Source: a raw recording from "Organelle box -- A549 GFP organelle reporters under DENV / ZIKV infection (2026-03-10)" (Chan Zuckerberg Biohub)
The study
Live A549 human lung adenocarcinoma cells, each well carrying one GFP-tagged organelle marker, were imaged in 3D every 6 h on a spinning-disk confocal in two uninfected wells, a Dengue-virus well and a Zika-virus well. The collection allows organelle markers and cell appearance to be compared across these conditions.

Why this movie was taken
It is one field of uninfected control well A1, one of 32 uninfected fields with this marker; it was not chosen for what it shows and may be uneventful. Left panel: GFP-tagged NPM1, a marker for the nucleolus, as a maximum projection that may not span the cells' whole depth, shown reduced in size with gamma 0.7 and fixed contrast; the brightest parts can saturate. Right panel: label-free phase of the same field, one plane, reconstructed from brightfield. Scale 0.353 µm per pixel. There are only 4 frames, at 0, 6, 12 and 18 h after the first, so cells can move, divide or detach unseen between frames. No virus was added to this well. No correction for bleaching, drift or focus was added. Fields of one well may overlap and are not independent replicates.

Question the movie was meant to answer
In uninfected cells, what do the NPM1 signal and the cells' number, position and shape look like over 18 h, and do they change, as a baseline for the infected wells?

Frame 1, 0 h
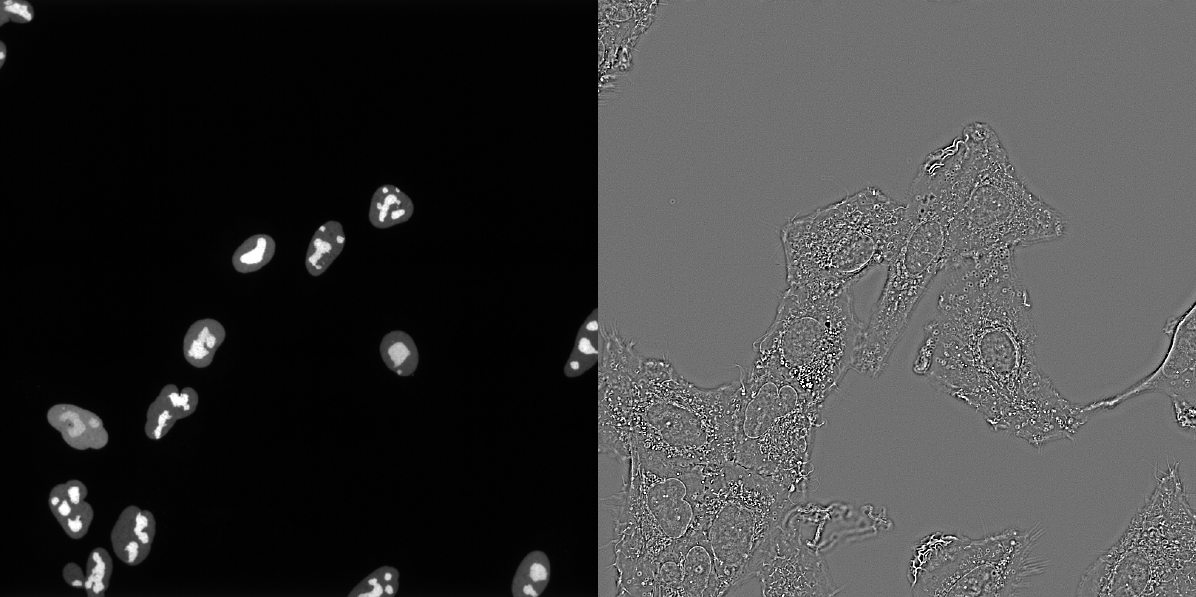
These A549 cells are an epithelial-type line, and their nucleoli are the factories where ribosomes begin. There, RNA polymerase I transcribes rDNA, and the new rRNA is processed and packed with ribosomal proteins. NPM1, a pentameric chaperone, binds rRNA and arginine-rich proteins and helps condense the outer granular component; it also exchanges with the nucleoplasm. In other work, blocking rRNA synthesis rounds nucleoli up or releases NPM1 into the nucleoplasm, and mitosis disperses it. Its distribution therefore reports nucleolar state, and this virus-free well shows how much it varies without infection.

At the start the cells appear to be in interphase: every nucleus visible holds NPM1 in one to several nucleoli above a dimmer nucleoplasmic pool, and no cell is rounded for division. Many nucleoli are irregular and lobed, consistent with active, fused nucleoli. One large nucleus keeps more NPM1 in its nucleoplasm relative to weaker nucleoli, one of which surrounds a dark hole; this could reflect different expression or nucleolar stress, and one frame cannot decide. Several nuclei are indented, and a small NPM1-containing body beside one may be a micronucleus or nuclear lobe. The cells are flat and granular, joined in a loose island with open space to spread into, and one reaches its neighbour by a long, thin process.

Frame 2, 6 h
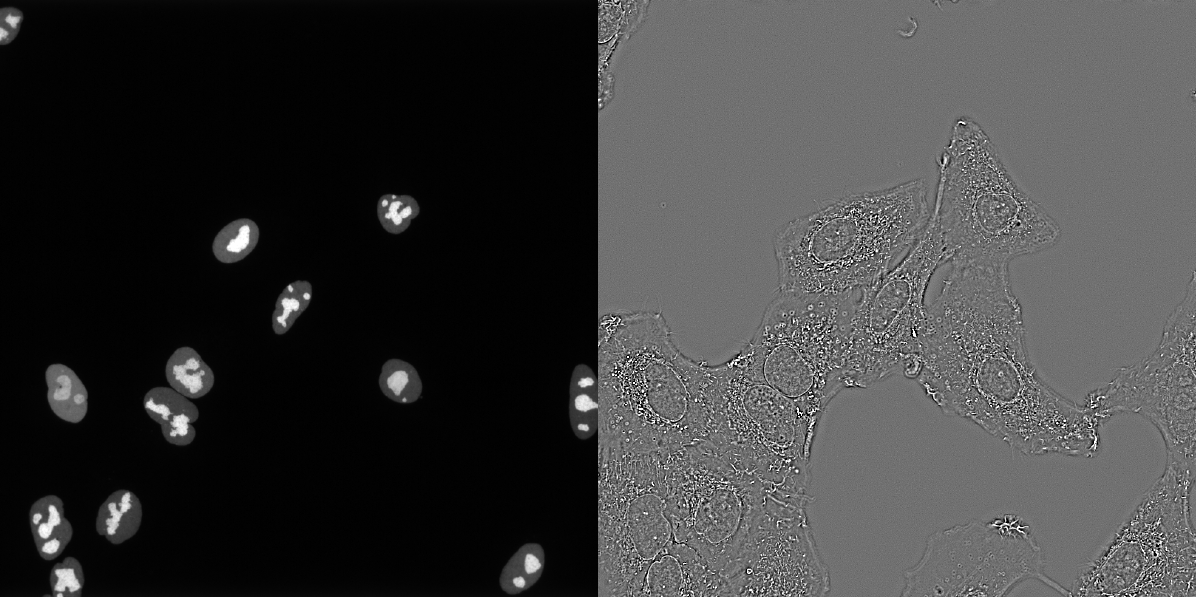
The cells spent these 6 h moving and tightening contacts while their nucleoli stayed assembled, as expected if ribosome production continues, though NPM1 does not measure it directly. Most nuclei can still be recognised by their nucleolar pattern, and none shows the dispersed NPM1 of mitosis. In two nuclei of the lower island, nucleolar bodies that were separate now look joined: one goes from four bodies to three, the other from two to one. Liquid-like nucleoli are known to coalesce on contact in human cells (PMC6879204), so fusion is possible, but nuclear rotation could equally make them overlap in the projection, and two frames cannot separate these.

The large nucleus keeps its high nucleoplasmic NPM1 and weak nucleoli, which hold only about three tenths of its signal against roughly two thirds or more in its neighbours; the small hole is still there. This persistence favours a stable cell-to-cell difference, perhaps in tagged-protein expression, over a brief stress response.

The slender cell moved down between its neighbours, closing the gap beside it, and the thin process gave way to a broad contact. Crawling and spreading probably drove both changes. One nucleus left view at the lower edge while the thin margin of a cell there stayed in the field, so migration is likelier than death.

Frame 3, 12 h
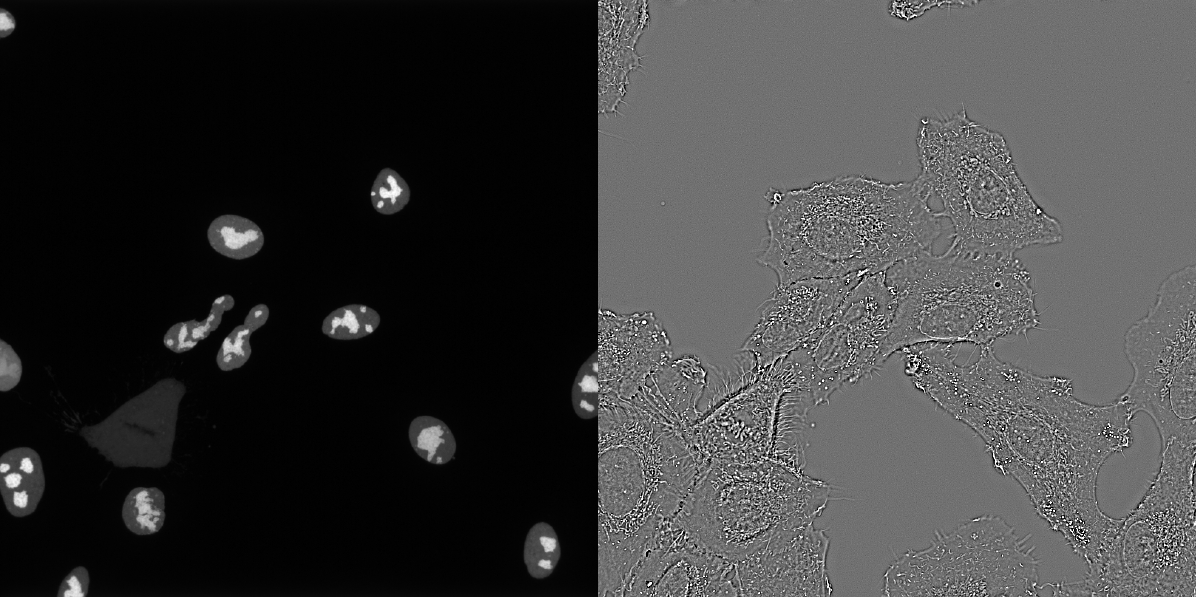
One cell has entered mitosis and taken its nucleolus apart. Its NPM1 now fills the whole cell evenly and faintly, except for a dark bar about 12 µm long and 2 µm thick; short, high-contrast bodies line up at the same place in phase, so this is very probably the chromosome plate seen edge-on at metaphase. In other work, CDK1 shuts off RNA polymerase I (PMC4449194) and phosphorylates NPM1, abolishing its RNA binding (reviewed in PMC13631568); nuclear envelope breakdown then lets it spread. The cell has pulled in its margins but stays angular, tethered by fine retraction fibres that also carry NPM1.

Just above it, two neighbouring cells have nuclei pinched into matching hourglasses, each still with assembled nucleoli. The crowded pair of nuclei at 6 h appears to account for these two and the mitotic cell, so one may have divided unseen. The hourglasses match each other in size and nucleoplasmic NPM1, and resemble the upper nucleus of the pair more than the lower, which fits sisters but does not prove it. Squeezing or faulty chromosome separation could explain their shape.

The nucleus whose four nucleolar bodies had become three, if followed correctly, again shows four, so overlap explains that change better than fusion. Judging by nucleolar pattern, the slender cell probably moved sideways and spread, as the neighbour below pulled away. The large nucleus, now cut by the field's edge, keeps its high nucleoplasmic NPM1.

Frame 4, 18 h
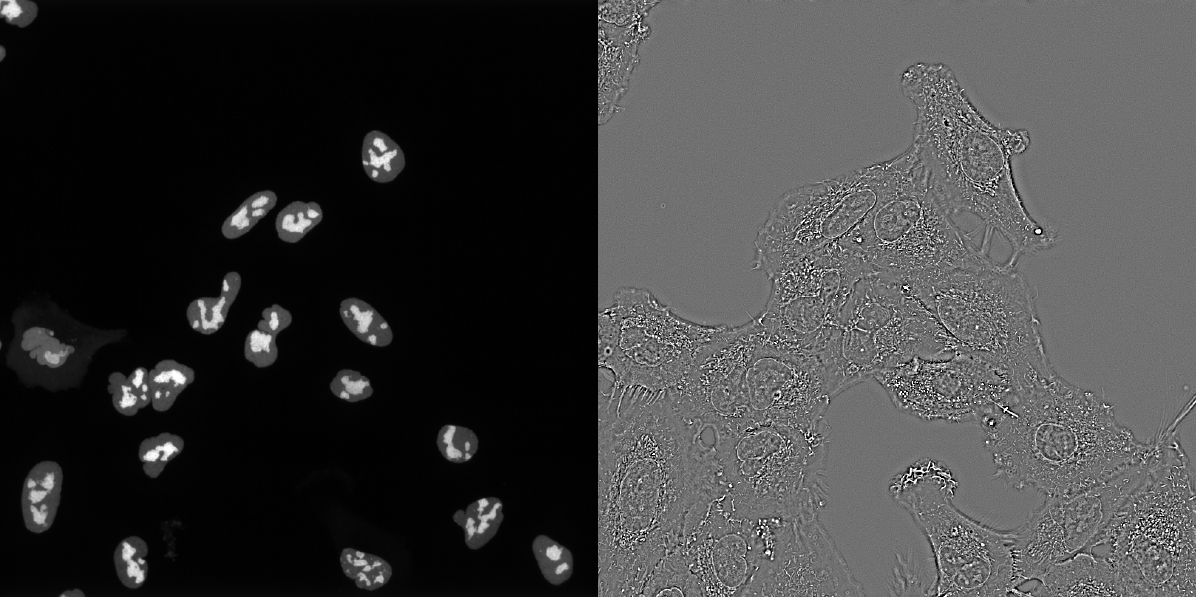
The population is growing: the mitotic cell is gone, and about 14 visible nuclei or mitotic cells have become about 20. Two touching nuclei near its former place, each with rebuilt nucleoli, are probably its daughters. In other work, RNA polymerase I restarts at mitotic exit as CDK1 phosphorylation is reversed (PMC4449194), and nucleoli can be counted within 1 to 3 h of anaphase (PMC13631568). Two more divisions probably passed unseen: higher up, a pair replaces one nucleus, and the long cell that stretched beside the gap is replaced by two cells with nuclei of about 115 and 142 µm² in place of one near 200. Immigration probably supplies others, including a cell at the lower edge.

At the left margin, a cell has a multilobed nucleus, weak nucleolar signal and NPM1 throughout its cytoplasm. It may be the one with high nucleoplasmic NPM1, but a bright sliver of another nucleus at the same edge could be that nucleus or a sister, so its identity is open. Recent mitotic exit with incomplete reimport fits; so does nuclear envelope rupture, which other cancer cells are known to undergo and repair in interphase (PMC12715200), or stress. The lower-edge cell has a much fainter cytoplasmic signal and its nucleolus split into several bodies.

Both hourglass nuclei remain pinched, making brief squeezing less likely. Elsewhere nucleoli stay assembled, so lobed nuclei and occasional cytoplasmic NPM1 belong in the uninfected baseline.

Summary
Nucleoli build ribosomes, and NPM1 helps condense their outer layer while exchanging with the nucleoplasm. In these uninfected A549 cells, interphase nuclei kept assembled, often lobed nucleoli throughout, though nucleoplasmic NPM1 varied between cells. From 0 to 6 h the cells crawled, spread and tightened contacts. Some nucleolar bodies looked joined at 6 h, but in what is probably one of those nuclei they were separate again at 12 h, so fusion is not established. At 12 h one cell was in mitosis: its nucleolus was gone, NPM1 filled the cell, and a dark bar about 12 µm long very probably marked its metaphase chromosomes. CDK1 is known to drive this disassembly. By 18 h that cell was gone, nearby nuclei with rebuilt nucleoli probably included its daughters, and pairs of nuclei had replaced two other single ones. Two neighbouring nuclei were hourglass-shaped at 12 h and remained pinched at 18 h. Also at 18 h, one cell with a multilobed nucleus had clear cytoplasmic NPM1, and a second, near the lower edge, showed a fainter cytoplasmic signal. Visible nuclei plus the mitotic cell numbered about 15, 13, 14 and 20, counting some cut by the edges, and the island became more crowded.

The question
The movie answers this partly. In all four frames NPM1 is most concentrated in nucleoli, with a weaker nucleoplasmic pool. The exceptions are one large nucleus, whose nucleoli held only about 30% of its signal at 0 and 6 h against roughly two thirds in most others, the mitotic cell at 12 h, and the two cells with cytoplasmic signal at 18 h. Cell number changed little through 12 h, then rose by 18 h, probably through both division and immigration. Positions and shapes changed in every interval as cells migrated, spread and remade contacts, but most stayed flat and attached, and no death was clearly seen. Six-hour gaps leave lineages uncertain, and cells cross the field's edges. One field cannot set the frequency of divisions, lobed nuclei or cytoplasmic NPM1, and it contains no infected comparison.

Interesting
1. Neighbouring hourglass nuclei (12 and 18 h). They could be sisters that stayed linked by a chromatin bridge, or cells deformed by crowding or cytoskeletal tension. The persistent shape is clear; their matching size and nucleoplasmic NPM1 fit sisterhood without proving it. Imaging every few minutes with labelled histone and lamin would show their origin, and releasing actomyosin tension would test squeezing.

2. Cytoplasmic NPM1 around a multilobed nucleus (18 h). The left-margin cell could be re-importing NPM1 after mitosis, have a ruptured envelope or be stressed. In another uninfected field of this collection, a multilobed cell showed cytoplasmic NPM1 in one frame and none 6 h before or after, while staying multilobed, which fits a transient leak. The redistribution is clear; the cause is not, and whether this is the high-nucleoplasm cell of 0 h is uncertain. A nuclear-import reporter with labelled lamin or cGAS, plus nascent rRNA labelling, would separate these.

3. A hole in a weak nucleolus (0 h, still present and slightly smaller at 6 h). It is darker than the surrounding nucleoplasm, so it is not simply nucleoplasm enclosed by a nucleolar lobe; something there excludes NPM1, perhaps a nucleolar cavity or compact chromatin. Confidence is low for a spot of about 1 µm in a projection. Full 3D stacks with fibrillarin, RNA and DNA labels would distinguish these, and photobleaching would test whether NPM1 around it exchanges unusually fast.

